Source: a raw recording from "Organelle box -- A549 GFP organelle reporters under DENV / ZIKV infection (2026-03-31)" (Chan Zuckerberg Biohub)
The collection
Live A549 human lung adenocarcinoma cells, each well carrying one GFP-tagged organelle marker, were imaged in 3D every 6 hours under Dengue virus, Zika virus or no infection (two uninfected wells). With this marker there are 9 Dengue, 9 Zika and 18 uninfected fields.

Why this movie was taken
It is one field of the Zika virus well D5, not chosen for what it shows, so it may be uneventful. Left panel: GFP-tagged CLTA, a marker for clathrin-coated vesicles, as the archive's maximum projection, which may not span the cells' whole depth; gamma 0.7, and the brightest parts can saturate. Right panel: label-free phase of the same field, one plane, reconstructed from brightfield. No channel reports which cells are infected. Four frames, at 0, 6, 12 and 18 h after the first; filming began a few hours after virus was added, exact delay and dose not given. 0.352 µm per pixel. Cells can move, divide or detach unseen between frames. Display contrast is fixed; bleaching, drift and focus are uncorrected. Fields of one well may overlap and are not independent replicates.

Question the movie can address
In a well given Zika virus, do the CLTA signal, cell shape or cell number change over 18 h, and does any change differ from uninfected fields?

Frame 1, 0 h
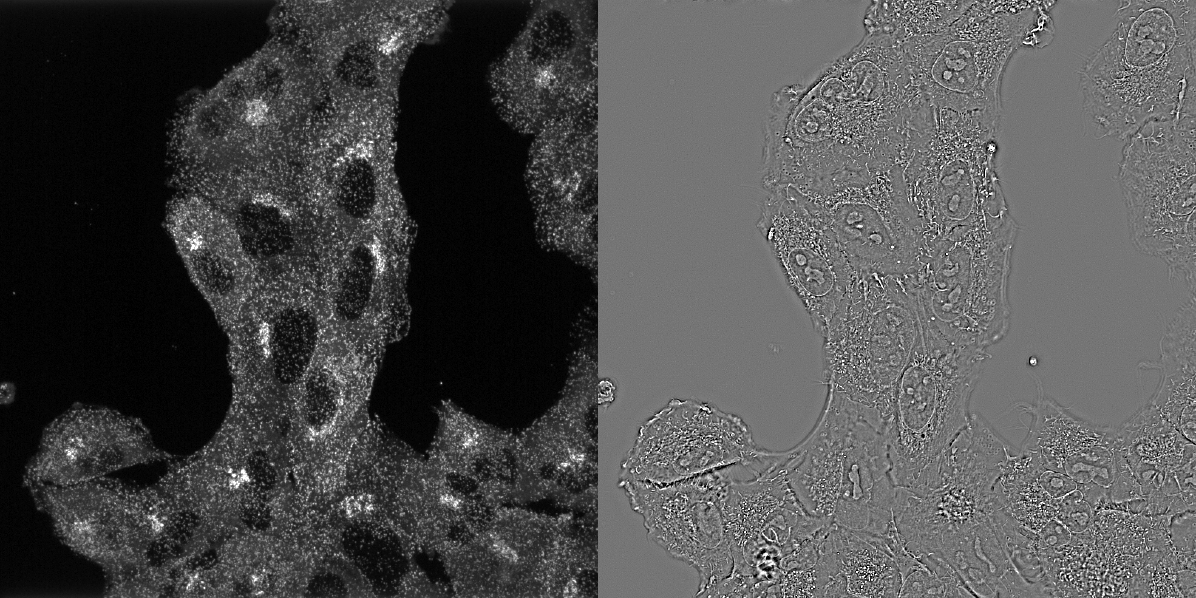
These A549 lung epithelial cells are running clathrin traffic at two main sites. Clathrin light chain A (CLTA) binds heavy chains to form three-legged triskelia, which assemble into coats, bud vesicles from membranes and are then recycled. The fine CLTA puncta scattered across each cell, some projected over the dark nuclei, are probably mostly coated pits and vesicles at or near the plasma membrane, with some on endosomes. The dense cluster beside many nuclei fits the trans-Golgi network and nearby endosomes, where clathrin sorts cargo toward lysosomes. The cytoplasmic haze between puncta is probably unassembled triskelia plus out-of-focus coats, and most nuclei exclude it.

In other work, Zika enters largely by clathrin-mediated endocytosis, fuses from acidified endosomes and replicates on ER membranes; its progeny pass through the Golgi. With virus added hours ago, much of the first entry has probably already happened, so the movie mainly tests whether later infection alters clathrin organisation, cell shape or survival.

At this point the cells look healthy: spread, joined in a sheet with open gaps, with smooth nuclei and clear nucleoli in phase. One refractile, granular body low in the sheet may be a dying cell or debris. Infection status is unknown, and cluster shape already varies from compact to crescent-like between cells.

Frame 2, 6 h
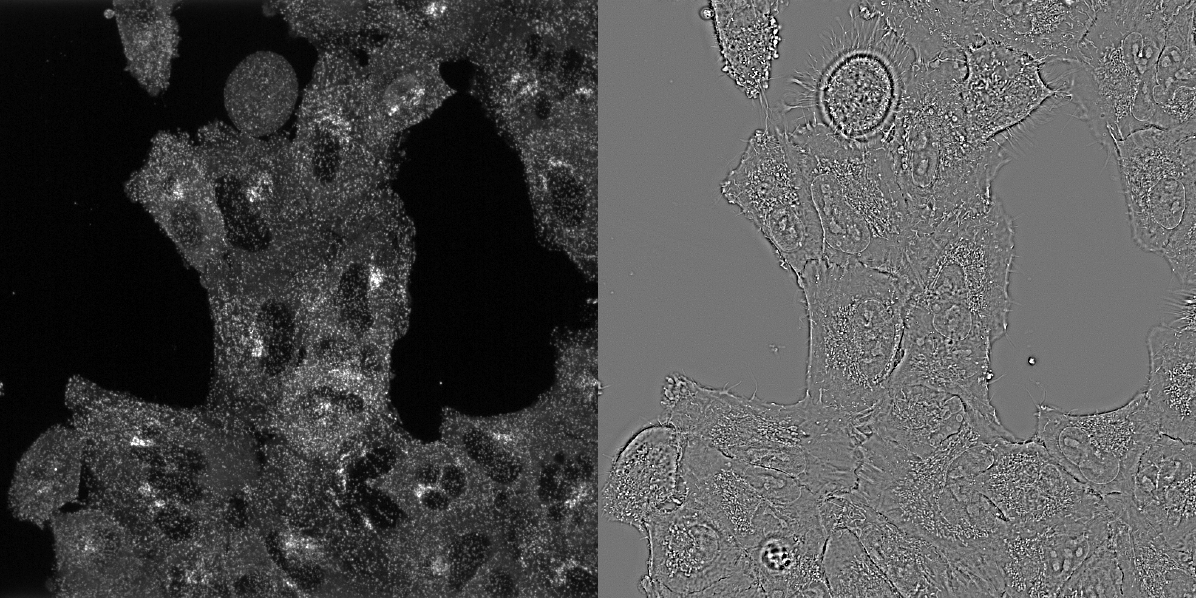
One cell at the upper edge of the sheet has rounded up, most likely to divide. It is now a smooth sphere, still tethered by radiating retraction fibres, and CLTA fills it as a fairly even haze with fine puncta, with neither a nuclear shadow nor a juxtanuclear cluster. That fits nuclear envelope breakdown and mitotic dispersal of the Golgi. In other work, some clathrin also stabilises spindle microtubules (PMC3567983), but no spindle is resolved here. Early detachment or death remains possible, though the cell shows no obvious blebbing.

Its neighbours stay spread and connected while rearranging. Cells have joined the central strip to the right-hand sheet across the top of the gap between them, and others along the lower left have extended into open space, probably by crawling; cover rises from about 56 to 64% of the field. Most interphase cells retain their puncta and compact or crescent clusters, so clathrin sorting sites appear largely intact. The low refractile body, now rounder and more sharply vacuolated, looks more like a dying cell or remnant. None of this is specific to Zika: uninfected fields also spread into their gaps, and one shows a similar smooth sphere on retraction fibres, filled with CLTA haze and puncta.

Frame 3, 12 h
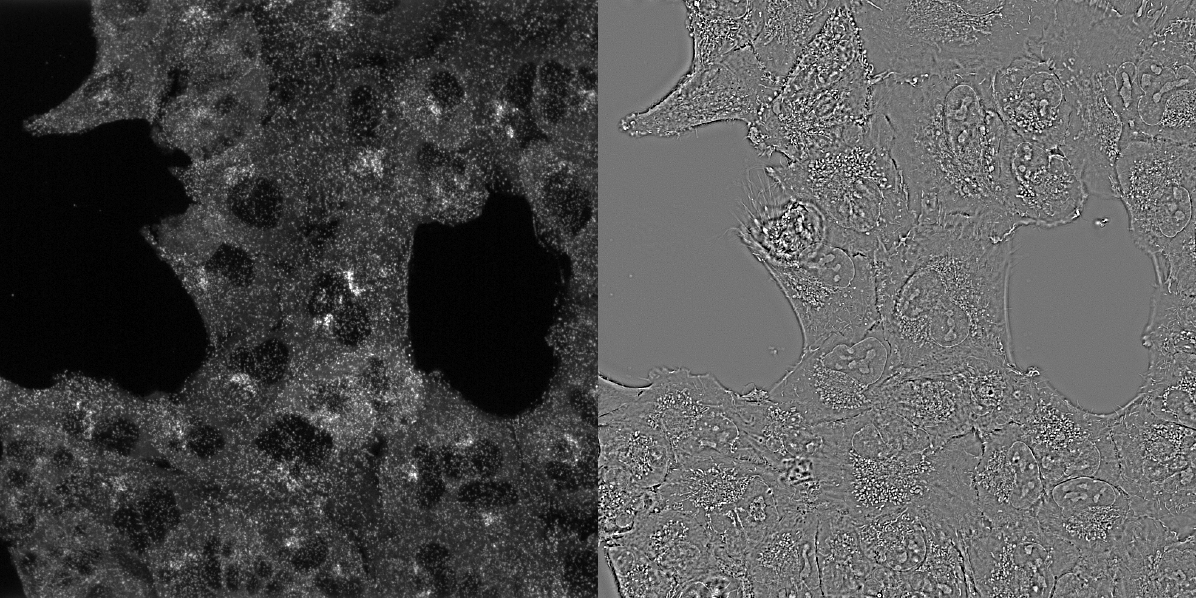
The sheet is spreading further into its gaps: cells have advanced down from the bridged top of the right-hand gap and filled much of the open lower-left margin, raising cover from about 64 to 77% of the field. Crawling, flattening and division could all contribute. Uninfected fields fill in over the same interval too, so this spreading is not a sign of infection. The sphere seen at 6 h is gone, with spread cells now around its former site, one of them wedge-shaped, densely granular and richer in CLTA haze. Division and respreading is likely, but no daughter pair can be traced, so mitosis remains unproven.

A different cell on the left margin of the central bridge has become rounded, granular and fringed by retraction fibres, with only diffuse CLTA around it. It looks rougher than the earlier sphere, so it may be contracting or dying, though early mitosis is possible.

Most other cells keep their puncta and juxtanuclear clusters. In one central cell the clusters lie on opposite sides of, and apparently over, a large or lobed nucleus. This may be a spread-out or divided trans-Golgi/endosomal array, but projection could exaggerate it. The cells' median CLTA signal has slipped by about 15% since 0 h, but uninfected fields dim by about 6 to 14%, so bleaching or cell flattening is a likelier cause than the virus. No Zika-specific change in clathrin organisation is evident.

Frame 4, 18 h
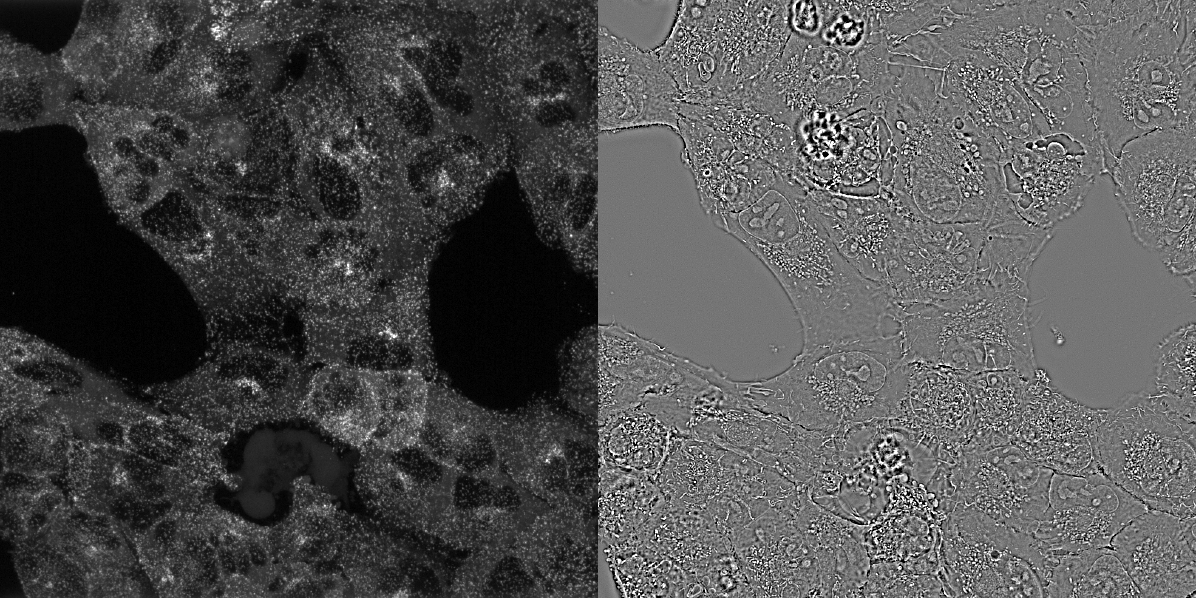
At least one cell in the lower sheet appears to have died, where spread cells lay six hours earlier. It has become a lobed body whose lobes look smooth and clear in phase around a refractile granular core, as if the cell had ballooned and its contents collapsed. Its CLTA is an even haze about as strong as the haze in living neighbours but without puncta, so coats have probably come apart while much of the protein stays behind; autofluorescence could add to it. A dark, largely CLTA-free space surrounds it, and a second granular body lies alongside. Three more refractile bodies now lie over the upper sheet. One coincides with a round patch of diffuse CLTA and could be the rounded cell from 12 h, which has left its site. They look more like dying cells or remnants than mitoses.

Survivors keep crawling: the left gap has shrunk and cells have bridged its upper end, while the right gap has shifted, narrowing beside the central bridge and opening on its far side with little net change. Most cells retain puncta and juxtanuclear clusters, so clathrin sorting sites persist. Smooth, sharply edged clefts now flank two cells of the upper sheet, either large vacuoles or fluid-filled spaces between cells. One margin cell contains several round CLTA-poor areas, possibly vacuoles or nuclear lobes.

Refractile, granular material roughly doubles in this interval. It also builds up in two other fields of this Zika well, with puncta-free, fragmented cells, but not in three uninfected fields. That fits virus-induced death, though one well cannot exclude a well effect. In other work, A549 cells given an Asian-lineage Zika clone showed no apoptosis at 24 h, while about 10% of cells infected with an African strain had begun it (PMC6912272), so the strain matters.

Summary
A549 cells assemble CLTA-containing clathrin coats at the plasma membrane for uptake, and at the trans-Golgi network and endosomes for sorting, then recycle the triskelia. At 0 h, scattered puncta and bright juxtanuclear clusters fit these two pools. At 6 h, one smooth, rounded cell on retraction fibres had no cluster or nuclear shadow, probably because it was in mitosis, and cells had bridged the top of the right gap. By 12 h that sphere was gone, and the sheet had filled much of its open margins, probably by crawling and spreading, perhaps helped by division. A rougher cell had rounded at the edge of the left gap. By 18 h at least one cell in the lower sheet had apparently died, leaving a lobed, puncta-free remnant with a granular core in a CLTA-poor space, and more refractile bodies lay over the upper sheet. The left gap had shrunk while the right gap had shifted. Most surviving cells kept their puncta and clusters throughout, so their clathrin sites persisted while the sheet rearranged and a few cells were lost.

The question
Partly. Compared with three uninfected fields from two wells, the CLTA pattern and the spreading do not differ clearly. Median CLTA signal in cells fell about 22% here over 18 h and 6 to 19% there, so bleaching or flattening can explain most of it; puncta density barely changed, and clusters lost prominence in uninfected fields too. Cover rose from 56 to 81% here, and by 32 to 35 percentage points in the uninfected fields. What differs is cell condition: refractile, granular material grew about fourfold here, and four- to sixfold in two other fields of the same Zika well, while uninfected fields ended at about half to 1.4 times their starting amount. Puncta-free remnants appeared in all three Zika fields and were not seen in the three uninfected ones. This fits death caused by the virus, but all Zika fields come from one well and infection is unmarked, so a well or inoculum effect remains possible. Cells entering and leaving prevent a reliable count of division or loss.

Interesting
1. The lobed remnant at 18 h sits in a sharply bounded, CLTA-poor space among living neighbours. Its haze is about as strong as theirs, so coats seem to have come apart with much of the CLTA still inside. The neighbours may be extruding or engulfing it, or it may have shrunk away from them. Another field of this well holds a fragmented, branching remnant instead. Death is likely, its route uncertain. Frequent 3D imaging with membrane, caspase and membrane-integrity dyes, plus viral antigen staining, would separate these.

2. Next to it, two compact cells show brighter CLTA and bright borders at 18 h. Cells at this place were already brighter than their surroundings at 6 and 12 h, before the remnant appeared, so a response to the dying cell is the weaker reading. They could be daughters of a bright cell, or cells crowded by the closing sheet. Confidence is low. Lineage tracking and a volume dye would test this.

3. Several cells contain multiple rounded CLTA-poor areas, notably a left-margin cell at 18 h, and smooth, sharply edged clefts flank two upper cells in phase. In other work Zika induces ER-derived vacuoles (PMC6971992), but lobed or multiple nuclei and spaces between cells are equally plausible: similar dark areas already appear at 6 h, and an uninfected field shows clefts that are gaps between cells. Confidence in vacuolation is low. DNA, ER and viral-protein labels, scored blind against uninfected cells, would decide.

